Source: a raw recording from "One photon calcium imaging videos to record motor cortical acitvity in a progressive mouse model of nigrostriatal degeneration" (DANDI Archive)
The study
MitoPark mice gradually lose nigrostriatal dopamine neurons. The authors imaged primary motor cortex (M1) repeatedly, at several ages, in MitoPark and control mice during a reach-to-grasp task, to follow cortical activity and skilled movement as striatal dopamine declines.

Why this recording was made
It is one of many sessions, not chosen for what it shows. MitoPark mouse ncb1903, 18-week age point, freely moving; no reach times are given. AAV-delivered CaMKII-GCaMP6f (brighter when calcium rises as a neuron fires) labels excitatory neurons, listed as layer 5 intratelencephalic, seen from the side through a prism lens with a head-mounted one-photon microscope. Left: fluorescence with out-of-focus glow; any blood vessels look dark. Right: local dF/F of the same field, about -0.4% (black) to +4.4% (white), with a 25 px blur subtracted to remove field-wide changes and each pixel zeroed at its 25th percentile; motion or vessel-width changes can also show. The clip covers 59.45 s (171 frames) of a longer recording; 7 raw 20 Hz frames are averaged per frame (0.35 s), blurring fast events. No motion or bleaching correction was applied here; scale not recorded; orientation may be rotated or mirrored.

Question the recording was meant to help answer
What activity do M1 neurons show at this age, and how does it compare across ages and with controls?

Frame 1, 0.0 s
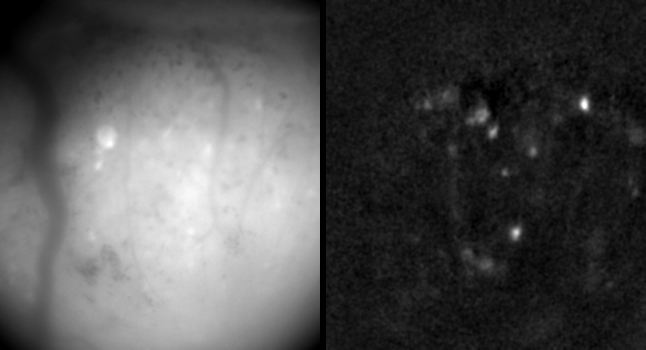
M1's excitatory neurons are being viewed from the side through a prism, among the vessels that supply them. Layer 5 intratelencephalic cells, the listed target, send axons to other cortex and to striatum on both sides, so they link motor cortex to the basal ganglia. When such a cell fires, calcium enters through voltage-gated channels, and GCaMP6f brightens within tens of milliseconds and fades over several hundred, so each flash probably reports a spike burst. In MitoPark mice, dopamine neurons lose mitochondrial function and degenerate progressively; by 18 weeks striatal dopamine is generally well reduced. The recording asks how M1 fires as this loss advances.

At this moment activity is sparse: two compact, soma-sized spots stand well above their baselines, a few neighbours are weaker, and most of the field is quiet. Several active spots coincide with small bright bodies in the fluorescence view, supporting a cellular origin. The brightest round body, beside the large vessel, shows no dF/F rise, so strong resting fluorescence does not mean firing; it may simply hold more indicator. The diffuse patches could be out-of-focus cells or neuropil, while the faint streak follows a thin vessel and probably reflects motion or vessel-width change. One frame cannot reveal a dopamine-related abnormality.

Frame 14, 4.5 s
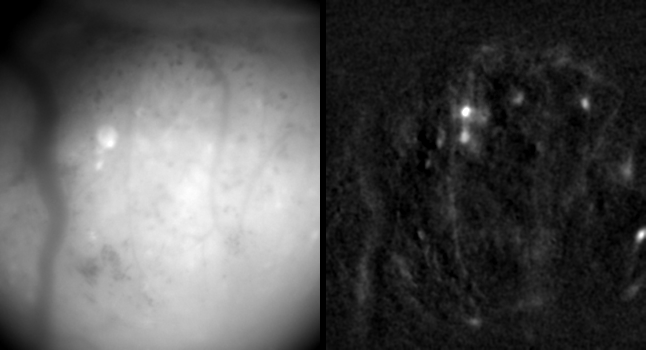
Different M1 neurons take turns firing, and the active set is largely replaced within 4.5 s. The lower central cell, active at the start, fades over about 2 s. A second cell, on the right, rises by 0.7 s, peaks near 1.4 s and is almost back to baseline by 3.8 s. The upper-right cell stays bright past 2 s before declining. GCaMP6f normally fades faster than that, so this cell probably kept spiking. By 4.5 s two neighbours beside the thin vessel are bright together, perhaps through shared input, although scattered light could contribute; the brighter one matches a new bright spot in raw fluorescence.

From 2.8 s, vessels and dark specks gain paired light and dark edges, which indicates a small tissue shift, probably as the mouse moved. The cell at the right edge starts brightening earlier, by 2.1 to 2.4 s, and keeps climbing to 3.8 s after the shift has passed its peak, so calcium explains it better than displacement; its tail could be a dendrite or a vessel edge. Without reach times, this turnover cannot be tied to reaching or to dopamine loss.

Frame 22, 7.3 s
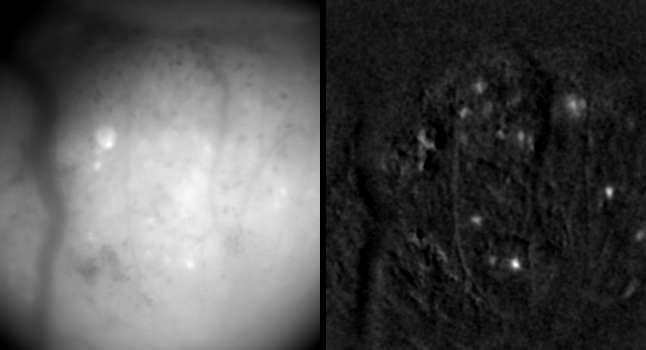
M1 firing passes to a larger, more scattered group of neurons, each active on its own schedule. The two neighbours beside the thin vessel are about equally bright at 4.9 s and dim by 5.6 s. Only the upper one clearly rebrightens at 5.9 s, probably from another burst, so scattered light cannot explain both signals and the two cells do not simply share one drive. From 5.9 to 7.0 s several new cells appear below and to the right, while an upper cluster lights up mainly between 6.3 and 7.0 s, perhaps through common input. By 7.3 s a lower central cell is brightest and has also emerged in raw fluorescence.

Most of these cells brighten while the tissue looks steady, which favours calcium over motion; vessel edges reveal a new shift only at 7.3 s. The right-edge cell fades smoothly through the same steady period, losing more than half its signal between 4.5 and 7.0 s, as expected when spiking wanes and calcium is cleared. Whether this broader recruitment accompanies movement or reflects dopamine loss cannot be judged here.

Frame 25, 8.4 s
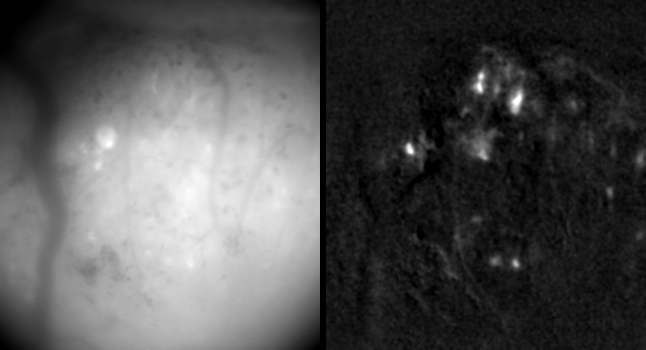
M1 activity now concentrates in the upper part of the field, where several neurons ramp up together while the cells that led at 7.3 s decline. One upper cell brightens steadily from 7.3 s. From 7.7 s its neighbour and a cell beside the large round body join it, and all three are strong by 8.4 s. GCaMP6f rises faster than this, so the climb of about 1 s probably reflects continued spiking whose calcium adds up, perhaps driven by shared input or local recurrent excitation. A diffuse patch below them also grows, consistent with out-of-focus cells or neuropil, and a compact spot emerges at its lower edge.

The first cell stretches upward into a second spot, and raw fluorescence shows a thin bright process there, possibly an active dendrite or an adjacent cell. Vessel-edge signals weaken as this ramp builds, which favours calcium over motion. The lower central cell dims toward its left neighbour's level, and the upper-right and right-hand cells fade too. Any link to reaching remains unknown.

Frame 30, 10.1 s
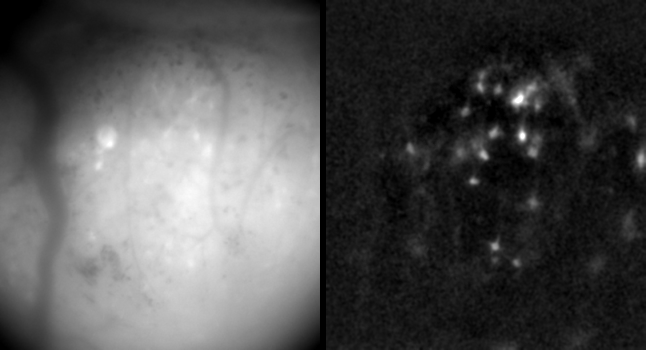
M1's upper cluster does not shut off together: some members fall silent as others keep firing and new neurons join, so activity spreads to more cells, each mostly weaker than the leaders at 8.4 s. The two-part upper cell and the cell beside the round body fade over about 1.5 s, as expected when bursting stops and calcium is cleared. Their upper-right neighbour stays bright throughout, which probably requires continued spiking. Shared input may have started the ramp, but it did not set a common end.

The compact cell below the diffuse patch peaks around 8.7 to 9.4 s with a tapering streak above it, possibly its dendrite, then weakens. To its right, a cell appears by 9.1 s and climbs through 10.1 s. More cells follow at 9.8 and 10.1 s, including two lower ones. A cell at the right edge also peaks at 9.8 s, but it lies well above the earlier right-edge cell, which stays quiet, so this is another neuron joining. Several recruits also emerge in raw fluorescence, and vessel-edge signals have largely gone by 9.4 s, favouring calcium over motion.

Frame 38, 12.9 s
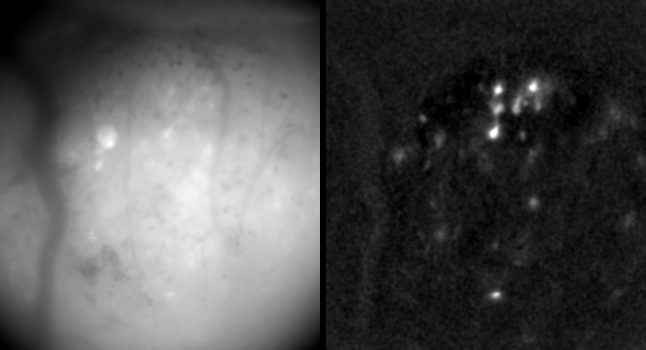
M1 activity narrows again: most of the scattered recruits fall quiet, while a few upper neurons strengthen. A vertical row of three spots takes over. The lowest, already lit at 10.1 s, strengthens from 11.2 s. The top one is moderately bright by 10.8 s, dips, and rebrightens to its peak by 12.9 s. The middle one joins last, climbing from 11.2 to 12.6 s, so firing does not simply spread along the row. A thin bridge joins the lower two, which may be a soma and its dendrite, but their separate onsets favour stacked cells. The lowest spot also emerges in raw fluorescence, and all three are strong before the large vessel's edge appears at 12.9 s, favouring calcium over motion.

The upper-right leader holds one soma-sized position until about 10.8 s and then fades, while a neighbour above and to its right, climbing since about 10 s, overtakes it at about 11.2 s. One cell's sustained spiking followed by a handover is the simplest reading. The dark surround there probably comes from the blur subtraction, not inhibition.

Elsewhere, a cell further down peaks around 11.5 s and fades, while an isolated cell far below switches on from 12.6 s, evidently outside the upper cells' schedule.

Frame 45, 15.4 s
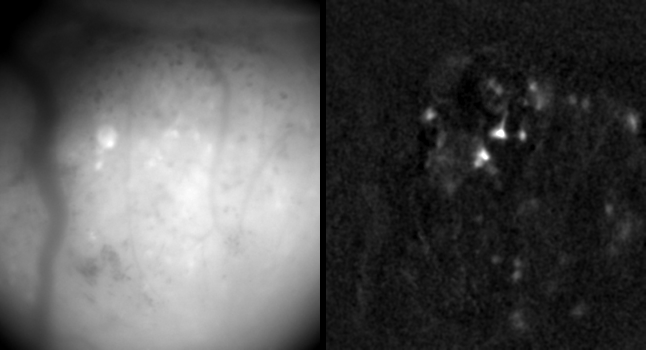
M1's upper ensemble hands over to neighbours: the vertical row and upper-right group fade gradually over more than a second, slower than one GCaMP6f decay, so their spiking probably tapered off rather than stopping at once. Right beside the row's lowest cell, a second body is lit by 14.7 s and dominates by 15.4 s, so this site's continuous brightness hides a switch between adjacent sources. The newcomer has a triangular body and one thin process rising from it, the shape of a pyramidal neuron with its apical dendrite. Spikes travelling back into that dendrite would open calcium channels there and light it too.

A lobed source below, probably overlapping cells, climbs sharply from 15.0 s as a spot to the right and a cell on the cluster's left edge brighten, perhaps through shared input. New spots in raw fluorescence match the leaders. The tissue shifts one way at 13.3 to 13.6 s and back the other way, most strongly, at 14.3 s; the new leaders climb after that peak, favouring calcium. The isolated lower cell has meanwhile gone quiet.

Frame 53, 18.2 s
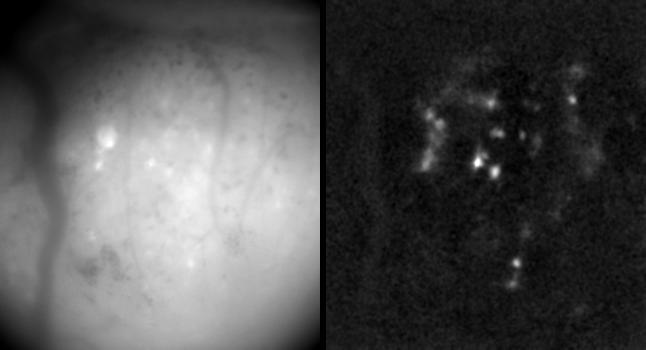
M1's active set turns over again, and the lobed source proves to be at least two neighbouring cells. Its upper-right lobe leads at 15.4 to 15.7 s and then fades; the lower-left lobe takes over by 17.8 s, and a separate cell just below-right strengthens through 18.2 s. Both late leaders emerge as spots in raw fluorescence. The triangular neuron and its rising process dim together, as expected if spiking slows and calcium clears from soma and dendrite alike.

Far below, one cell brightens sharply between 15.7 and 16.4 s and remains strong past 17.1 s, so it probably kept bursting. An upper-right cell follows a similar course, which could reflect shared input or coincidence.

By 17.8 s a ragged band also lights up beside the large round body. Paired edges at 16.4 to 16.8 s reveal movement there, but the later band lacks a clear dark partner, suggesting several cells or neuropil, with some displacement still possible.

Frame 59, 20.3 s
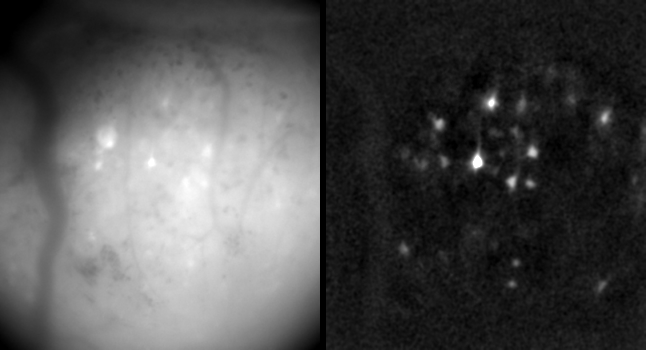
M1 activity shifts from the diffuse band to discrete pyramidal neurons, and one cell dominates throughout. The lower-left lobe stays strong for over 2 s, longer than one GCaMP6f decay, so it probably keeps bursting. As it strengthens, a thin process rising from it becomes clear by 18.9 s. An upper cell brightens too and shows its own upward process, and raw fluorescence contains spots at both bodies. These are probably apical dendrites lit by back-propagating spikes; with the earlier triangular neuron, their shared direction suggests that the pial surface lies toward the top.

Other cells follow separate schedules. The dominant cell's lower-right neighbour fades after 18.5 s. Further right, one cell peaks near 19.6 s, and its left neighbour takes over by 20.3 s. Scattered cells join from about 19.6 s, while the far-lower pair dims, so recruitment is broad but not synchronous.

The band beside the round body breaks up as one compact cell there peaks near 19.9 s, supporting a partly cellular source.

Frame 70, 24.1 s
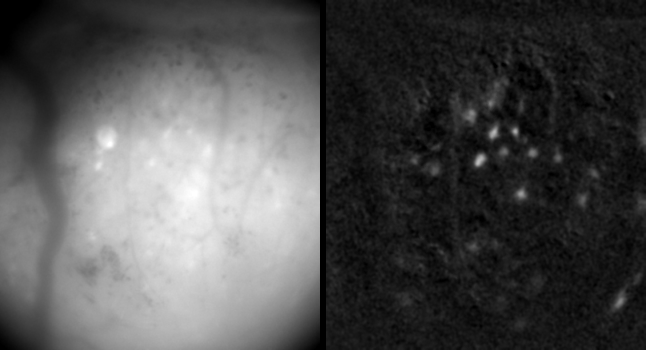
M1's dominant neuron winds down and no single cell replaces it; activity spreads over several moderately active neighbours. Its soma holds steady at about 7% above baseline through 21.7 s, then dims to about half by 23.4 s, slower than the briefest transients here, so its spiking probably tapered off. Its apical process fades first, losing about half its signal between 20.3 and 21.3 s while the soma is unchanged. A weak signal sinking into background as firing wanes cannot alone explain that: spikes may have invaded the dendrite less, or the tissue shift that begins at 21.0 s may have moved the process out of focus. By 24.1 s the spot at the soma is elongated and slightly displaced, so a neighbour probably contributes.

To the right, a teardrop-shaped cell peaks at 22.4 to 22.7 s, tapering upward like the earlier pyramidal neurons. In a tight central group, one cell leads from 21.7 s, but a distinct neighbour leads by 23.4 s; others strengthen by 24.1 s, including one lower down.

Thin vessels light up along their length at 22.7 s, suggesting narrowing or a shift in position or focus. The compact cells follow different time courses, favouring calcium, but the lower-right streak from 23.4 s could be a dendrite or displacement.

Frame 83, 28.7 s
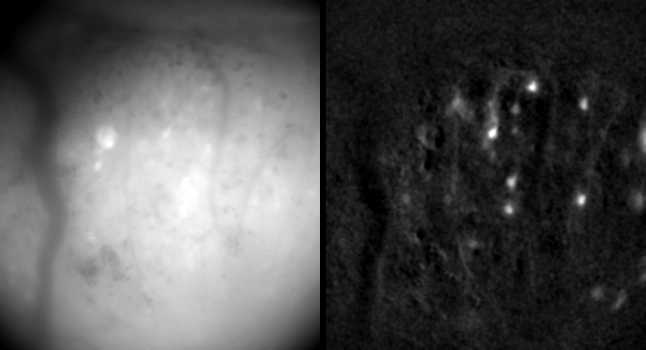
M1 activity narrows from the dispersed central group to one persistent neuron, then spreads again, and several cells burst repeatedly. The persistent cell leads from 24.8 s, dips by about a third near 26.9 s and recovers, and is still bright at 28.7 s, far longer than one GCaMP6f decay, so it probably keeps spiking in renewed bursts. Its right neighbour dims by 25.5 s, rebrightens at 26.2 s and fades again. A right-hand cell active at 24.5 s falls to about half, then returns more strongly by 27.3 s. Turnover therefore includes re-use of the same neurons.

An upper cell joins from about 25.9 s, another to its right from 27.3 s, and two stacked cells below by 28.7 s; both upper recruits also emerge in raw fluorescence. A process above the persistent soma becomes clear only at 28.0 s, perhaps an apical dendrite lit by stronger bursting, although its arched top suggests other processes contribute.

The large vessel darkens intermittently, probably from movement or focus, while these compact signals persist, favouring calcium.

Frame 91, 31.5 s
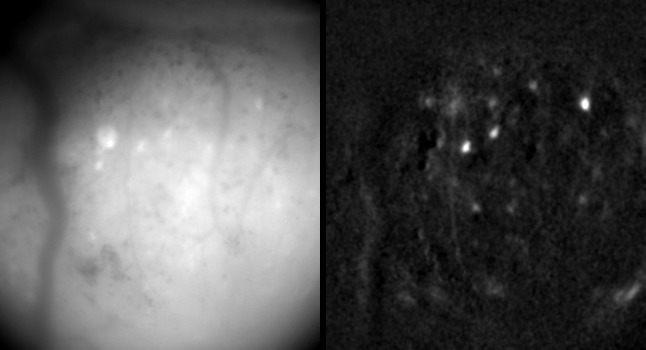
M1 activity passes from the long-active neuron to a neighbour and an upper-right cell, while most others fade. Just below-left of the persistent soma, the neighbour switches on between 29.0 and 29.7 s along with two cells beneath it, and a triangular cell further down strengthens by 30.1 s. This near-simultaneous start could reflect shared input, but the lower recruits weaken by 31.5 s while the neighbour stays bright, so their spiking probably ends at different times. The upper-right cell also strengthens and holds, and both leaders emerge in raw fluorescence.

The persistent neuron dims from about 30.1 s but remains visible, probably firing less after roughly 5 s in the lead. As its upward process fades, a separate spot remains above it, so part of what I read as an apical dendrite is probably another cell.

Edges beside the round body and large vessel at 31.5 s indicate renewed movement or vessel change, but both leaders were bright beforehand, favouring calcium. The elongated lower-right signal remains ambiguous.

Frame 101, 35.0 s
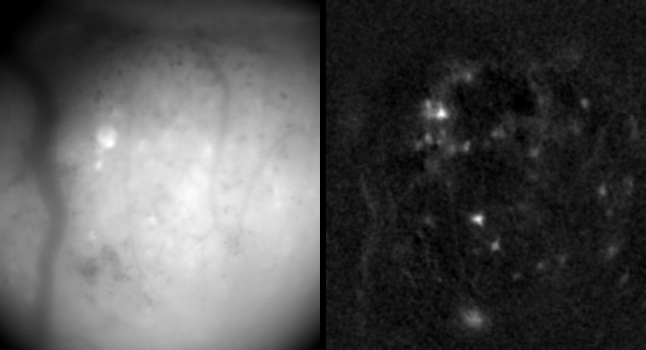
M1 activity passes from its two leaders to a cluster beside the large round body and to separate cells far below. The lower neighbour and the upper-right cell dim over about 3 s, much slower than GCaMP6f clearance, so their spiking probably tapers off rather than stopping abruptly. The formerly persistent neuron also fades, and weak spots beside it by 33.2 s suggest that several cells share that site.

Near the round body, three compact spots are lit by 33.2 s. Dark partners appear as the tissue shifts, most strongly at 33.6 s; displacement inflates the spot on the body's right rim, but explains little of the other two. By 35.0 s the dark partners are gone and an upper pair is brighter, favouring calcium. Well below, a triangular cell flickers weakly from 32.5 s, then rises sharply between 34.3 and 35.0 s and emerges in raw fluorescence, consistent with a strong burst. A cell just below it and a broader, probably out-of-focus source further down also brighten by then, perhaps through shared input. The dark upper area need not mean inhibition, since blur subtraction and baseline choice can produce it.

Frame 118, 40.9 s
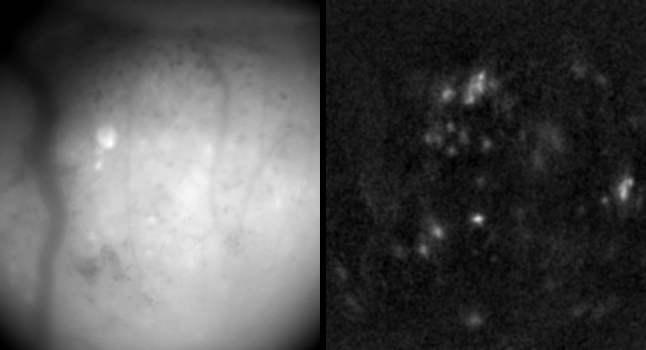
M1 activity leaves the round-body cluster and spreads to scattered neurons, while one triangular neuron keeps recurring. That neuron dims at 36.0 to 37.1 s, rebrightens at 37.8 s and is bright again at 39.9 to 40.9 s; fluctuations over nearly 6 s suggest repeated bursts, each renewing its calcium. At the right, one cell peaks at 35.7 to 36.0 s and fades, and a different cell about a soma's width below it takes over at 38.8 s, a handover between neighbours rather than a repeat. A cell below the triangular one peaks at 37.1 s and is weak by 37.8 s, as expected after a brief burst.

Lower left, a cell with an upward process, probably an apical dendrite, leads at 37.8 s; a neighbour just below-right replaces it by 39.9 s. The broad far-lower source fades over about 5 s, consistent with waning activity in several blurred cells. By 40.9 s, upper and right-edge groups light up.

Vessel edges mark movement at 36.0 s. The lower pair near the round body overlies that bright body, but displacement this small accounts for almost none of its signal, and its left member decays smoothly after 36.0 s like calcium; a focus change remains possible. The later groups appear while vessels look steady, favouring calcium.

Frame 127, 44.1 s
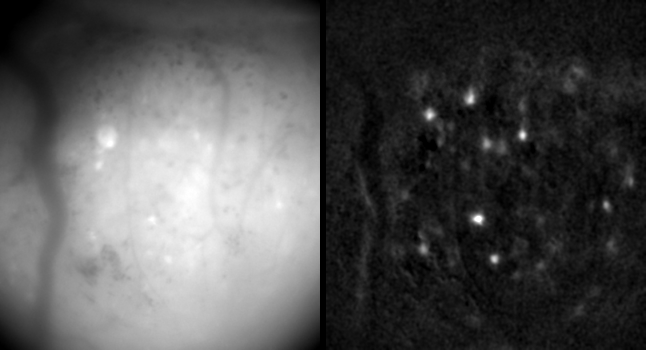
M1 firing leaves the upper and right-edge groups for well-separated pyramidal neurons, each on its own timetable. The upper group thins until mainly its lowest cell remains by 42.7 s. That cell is bright again at 44.1 s, so neighbours that lit together do not stop together.

To its lower right, one neuron climbs from faint at 41.3 s to bright at 42.7 s, probably through continued spiking, and holds through 43.4 s. A thin process rises from it by 43.0 s, and another from a weaker neighbour at 43.4 s. Both are probably apical dendrites, matching the orientation inferred earlier. A right-hand cell stays strong from 42.0 to 43.0 s, then fades.

The recurring triangular neuron sinks to less than half its earlier signal by 43.0 s, then bursts again by 43.8 s, just after a cell below it switches on at 43.4 s. Both emerge in raw fluorescence, favouring calcium despite vessel-edge shifts at 43.0 and 44.1 s. The upper-left cell rises from 42.7 s and is already bright at 43.8 s, when the tissue is nearly still, so firing rather than displacement makes it prominent.

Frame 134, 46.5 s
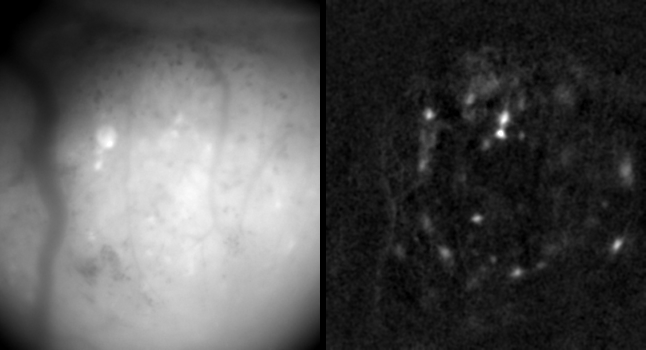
M1 firing passes from the triangular neuron to a tightly stacked upper pair as several peripheral cells join. The triangular neuron stays bright through 44.8 s, then dims gradually to 46.5 s, too slowly for a single GCaMP6f decay, so its spiking probably tapers off. The cell below it fades alongside, and so does the upper-right neuron with its upward process.

Just left of that neuron, the pair is faint at 45.5 s and climbs to become the brightest site by 46.5 s, consistent with calcium building up over repeated spikes. The lower spot is clearer first, and it sits exactly where the triangular pyramidal neuron fired at 15.4 s, so that cell has probably been recruited again. Two matching bodies emerge in raw fluorescence, favouring neighbouring cells over one soma and its dendrite, although a thin process also rises from the upper one. Below, a left-hand cell and a right-edge cell appear by 46.2 s, perhaps through shared input.

The upper-left cell weakens and brightens again by 46.5 s, suggesting renewed firing. A new elongated band overlies the round body as vessel lines appear; the tissue shift then is too small to create most of it, so blurred cells or neuropil, or a focus change, are likelier.

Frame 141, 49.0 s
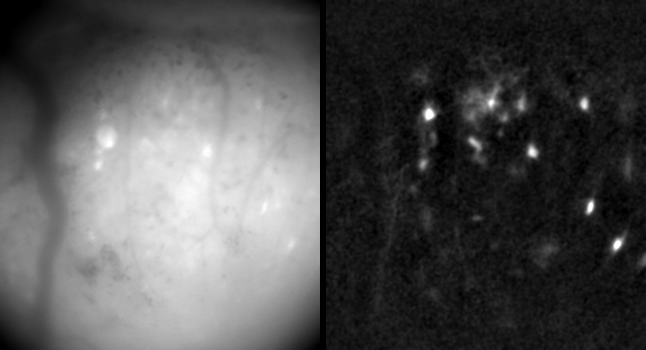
M1 firing leaves the stacked upper pair and is taken up by a separated set of neurons across the upper and right parts of the field. The pair's lower cell weakens first while the upper stays bright through 47.2 s, then both dwindle by 49.0 s; their different courses support two neighbouring cells.

The upper-right cell and a central cell are faint at 47.6 s and clear by 48.3 s, when an elongated source appears to the central cell's left. A lower-right neuron then climbs through 49.0 s as the right-edge cell below it rebrightens. These staggered starts within about 1.5 s could reflect shared input recruiting cells at different latencies. The lower-right neuron shows a faint rising process, probably its apical dendrite. Within the diffuse upper patch, a compact cell with its own process emerges, suggesting that focal firing joins blurred neuropil or deeper cells.

The central, lower-right and right-edge cells also emerge in raw fluorescence and strengthen as vessel lines fade, favouring calcium. The beaded chain beside the round body runs toward a vessel branch, but its beads keep separate schedules: the lowest peaks sharply at 47.6 s and decays within about a second, while the topmost, the upper-left cell, stays bright. Together with the very small tissue shift, that favours several active cells over displacement.

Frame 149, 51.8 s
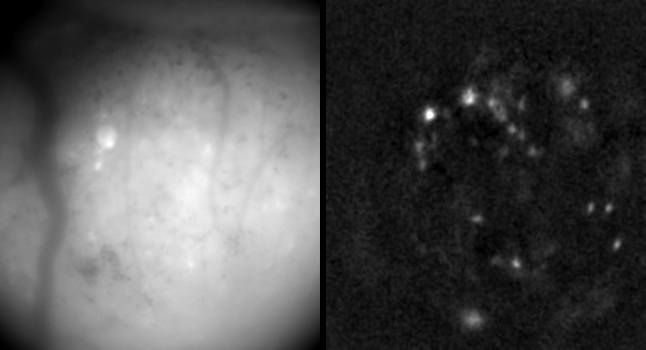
M1's separated ensemble winds down, and weaker firing passes to neighbouring cells and to others far below. The central, upper-right, lower-right and right-edge cells are strong through 49.3 s and then dim over about 2 s, slower than one GCaMP6f decay, so their spiking probably tapers off. Beside the lower-right neuron, a left neighbour appears at 50.0 s and fades, then a right neighbour rises from 50.7 s and matches it by 51.4 s, so even adjacent cells fire on separate schedules. A cell left of centre flashes at 50.0 s and is nearly gone by 50.7 s, as expected after one brief burst.

In the upper patch, the haze thins while its compact cell persists, and a neighbour to its left climbs by 51.8 s. Below, a cell emerges at 51.4 s, also in raw fluorescence, alongside a broad, probably out-of-focus source.

The upper-left cell stays bright after the vessel edges seen at 50.0 s disappear, which strengthens the case for sustained firing.

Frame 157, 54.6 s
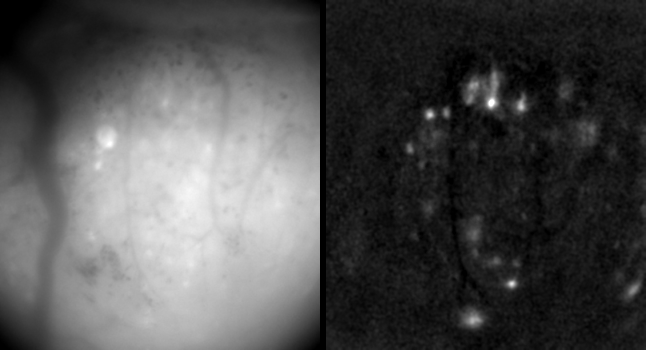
M1 firing passes along a row of upper neurons, each on its own schedule. The upper-left cell stays bright as its right neighbour switches on by 52.8 s, then both weaken. A neuron further right rises over about a second from 52.8 s. Between them, the earlier leader gives way by 54.2 s to a broad, streaky source as its right neighbour lights up. By 54.6 s this neighbour dominates and has emerged in raw fluorescence. It is the compact cell of the upper patch, which had faded by 53.5 s and now bursts again. A long streak rises from it, probably in part its apical dendrite, but the streak's middle stretch already glowed at 52.1 to 52.8 s while the soma was fading, so another source lies along it.

A central cell flashes at 52.8 s and fades within about 1.4 s, as expected after a brief burst. Below, activity shifts to a left neighbour and then to a cell further down, also visible in raw fluorescence, while the broad far-lower source persists.

From 54.2 s thin vessels darken without clear bright partners, suggesting dilation or a focus change. A focus change could also contribute to the new diffuse patches and the right-edge streak, but explains the compact leader less well.

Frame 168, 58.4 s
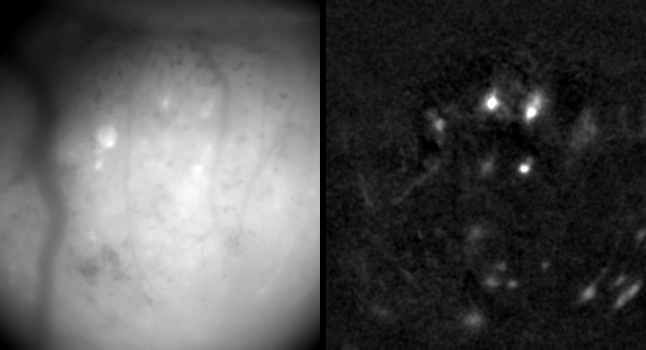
M1 firing condenses from the upper row into three compact neurons. The upper leader stays bright for almost 4 s, dipping near 57.7 s and rebrightening by 58.4 s, so it probably keeps bursting. The streak above it is nearly gone by 56.7 s although the soma is then about as bright as at 54.6 s, and it does not return when the soma rebrightens. Either spikes no longer fill the dendrite as well, or much of the streak belonged to another source or left focus.

The leader's right neighbour fades by about 56.7 s. Beside it, a blurred source builds from 56.0 s and sharpens into a bright cell by 58.4 s, another handover between adjacent sources. A central neuron climbs from faint at 56.7 s to very bright at 57.7 s, probably through repeated spikes. These last two emerge in raw fluorescence and outlast the fading vessel lines, favouring calcium. The lower cell and broad far-lower source wane.

At upper left, a cell flashes from 57.7 s and peaks at 58.1 s. A dark patch lies beside it, but the tissue shift is too small to produce the spot, and a cell at this same place peaked at 19.9 s, so it is probably firing again. The lower-right streak becomes several parallel elongated sources, perhaps cells stretched by lens aberration, though processes or movement remain possible.

